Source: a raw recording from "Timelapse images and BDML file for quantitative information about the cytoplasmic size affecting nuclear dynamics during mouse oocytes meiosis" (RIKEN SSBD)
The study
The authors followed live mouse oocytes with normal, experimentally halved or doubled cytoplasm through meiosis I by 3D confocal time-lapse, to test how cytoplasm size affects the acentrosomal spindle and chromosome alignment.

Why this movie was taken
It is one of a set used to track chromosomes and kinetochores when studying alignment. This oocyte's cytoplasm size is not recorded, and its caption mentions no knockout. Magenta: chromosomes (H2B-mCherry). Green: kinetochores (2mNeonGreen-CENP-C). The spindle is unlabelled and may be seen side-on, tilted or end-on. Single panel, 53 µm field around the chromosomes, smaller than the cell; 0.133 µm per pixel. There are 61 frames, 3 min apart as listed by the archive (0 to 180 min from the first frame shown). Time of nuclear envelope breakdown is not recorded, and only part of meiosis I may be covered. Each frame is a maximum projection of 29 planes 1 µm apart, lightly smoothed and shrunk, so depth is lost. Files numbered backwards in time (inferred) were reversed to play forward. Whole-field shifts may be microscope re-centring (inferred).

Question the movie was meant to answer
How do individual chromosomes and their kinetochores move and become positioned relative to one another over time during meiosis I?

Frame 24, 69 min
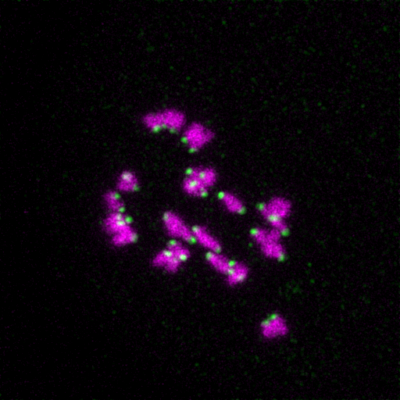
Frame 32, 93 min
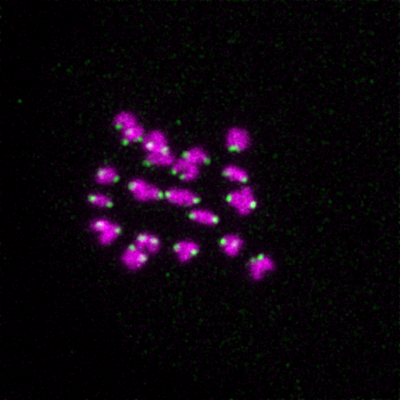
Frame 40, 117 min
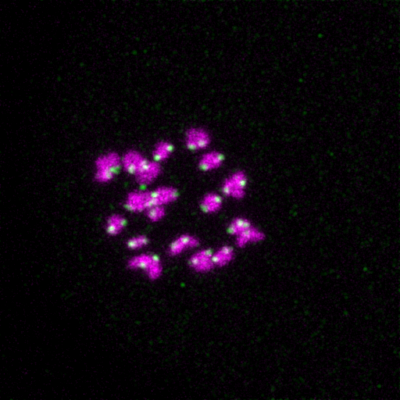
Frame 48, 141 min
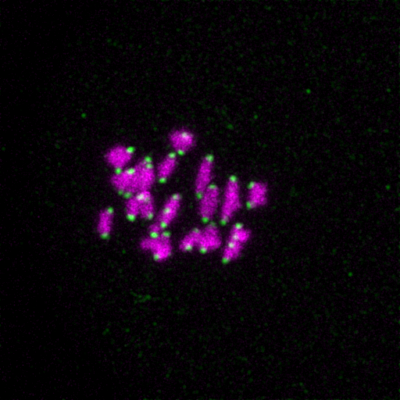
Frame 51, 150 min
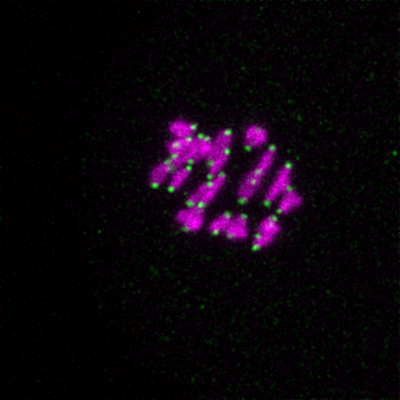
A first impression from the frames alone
Bivalent axes swing much farther than bivalent positions. Frames: from 102 to 129 min the shared axis of CENP-C pairs turns about 80-90°, but the positional pattern turns only about 30°, so the array's long side ends across the axis. Inference: pole-to-pole direction may be re-specified inside an existing chromosome array, without the chromosomes being carried round. Repeated attempts at bipolarity are described in mouse oocytes (PMC7253481, cited in the notes). An axis pointing partly toward the viewer would exaggerate the projected swing.

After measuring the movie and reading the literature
Spindle axis swings more than chromosome pattern, in projection
In one mouse egg cell, all 11 chromosome pairs that could be followed swung 73-100 degrees in about half an hour while their layout turned only about 33 degrees, but flattened images cannot tell a true change of spindle direction from the whole spindle tilting in depth.

The test that would decide this finding could not be run. It needs 3D positions or spindle-pole markers, and the movie is a maximum projection with neither. My substitute, recovering 3D rotation from 2D tracks, failed its control: with one rotation shared by centres and pairs, the real data fitted worse than 5 of 5 falsified swings.

What is seen is solid for one event in one oocyte. Between 102 and 129 min, 11 of 11 bivalents that could be followed swing their projected axes by 73-100 degrees, 89 on average (84-93), while the layout of their centres turns 33 degrees (25-40). An automated measure gives 80 and 31. By frame 46 the gap has shrunk to 41 degrees. The whole chromosome cloud ends with its long side across the pair axis, although the 11 tracked centres alone do not. Pairs stay parallel, so this is a collective turn rather than many unrelated flips.

Projection could have produced the mismatch. Pairs are foreshortened before and during the swing, and one becomes a single spot. When an axis points steeply toward the viewer, a moderate real turn sweeps a large projected angle while the plate, seen nearly face-on, hardly rotates. For a rigid turn without spin, geometry predicts an apparent layout turn of 19 to 52 degrees, depending on true pair length; 33 lies inside. Against this reading, the lengths measured later predict only 19-24 degrees, so extra spin or pair stretching must be assumed, and structure fitted to the centres alone did not predict the pair directions. Congression is probably also at work.

The other movies add little. In L17 the axis moves about 50 degrees between well-defined ends while the layout hardly turns, but it passes through a nearly end-on view where the axis is undefined, and its layout tracking was not checked by hand. L3 shows no swing and L9 is not testable. That is 1 loose repeat in 3.

Nearest in print, PMC7253481 describes repeated attempts at bipolarity in mouse MI, and PMC11423871 notes whole MII spindles rotating during imaging. The likely source paper could not be opened. What is left as new is a measured mismatch in one oocyte, cause untested. I put whole-spindle 3D rotation with some congression at about 55%, and re-specification of the axis inside a largely stationary array at 20-25%.

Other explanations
R1, pole direction re-specified inside a chromosome array that is not carried round (first reader), about 25%. For: axis and layout differ by 56 deg in projection; centres alone do not predict pair directions; shared-rotation fits are no better for real than false swings. Against: projected pairs stay parallel (R at least 0.89), with no visible apolar or multipolar interval; the layout does turn 33-41 deg; poles unlabelled; depth lost.
R2, congression onto a plate as the main cause, about 18%; probably contributes to the best explanation. For: the projected area of the centres falls to about 0.68; it can leave the long side across the axis. Against: alone it does not turn already parallel pairs by about 89 deg. Foreshortening could produce the same contraction.
R3, tracking error, noise or a splice, about 2%. Automated and hand measures agree, 11 of 11 bivalents swing alike, 1 px jitter changes little.

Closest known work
Nearest: PMC7253481 (opened, passages). MI mouse oocytes make multiple attempts to reorganise an apolar or multipolar microtubule mass into a bipolar spindle. Same cell and stage. It labels microtubules; the passages read do not compare pair axis with chromosome positions. Left as new: only the measured projected mismatch in one oocyte, with cause open.
PMC11423871 (opened, passages): live mouse MII spindles often translated or rotated, and those leaving the image plane were discarded. Whole-spindle turning is known, but MII and treated as a nuisance.
PMC12457643 (opened, passages): defines plate and spindle axis by PCA of 3D chromosome positions; axis swing not addressed in the passages read.
PMC6063951 (opened, passages): single driving bivalents rotate relative to the spindle axis before migration; not a shared axis.
PMC12214816 (opened, passages): timing of bipolarisation under MPS1; no axis re-specification in the passages read.
Kitajima 2011 and Kyogoku 2017: seen in reference lists, not opened.

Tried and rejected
- Structure from motion on centres alone: 41 deg turn by frame 44, pair directions not predicted (rms 5.3 px). Favours decoupling on its face, but the projected centres are about 99% rank 2, so depth is poorly fixed.
- Joint fit with free pair length needed up to 8-fold stretching; unphysical.
- Joint fit with congression looked convincing (2.8 and 1.8 px) but also fitted false swings; not used as evidence.
- Rigid fit with near-constant pair length: real data fit worse than 5 of 5 false sets.
- Separate rotations for centres and pairs: lower cost (2355 against 2829) with 33 more parameters, centres no better, solution nearly end-on.
- L17 swing over frames 22-34 (axis 53 to -11 deg): dropped, because axis intervals there are about 30 deg each way.
- The 24 px length that best matched the layout turn: not used alone, because later pairs measure 29-31 px on average in six bivalents.

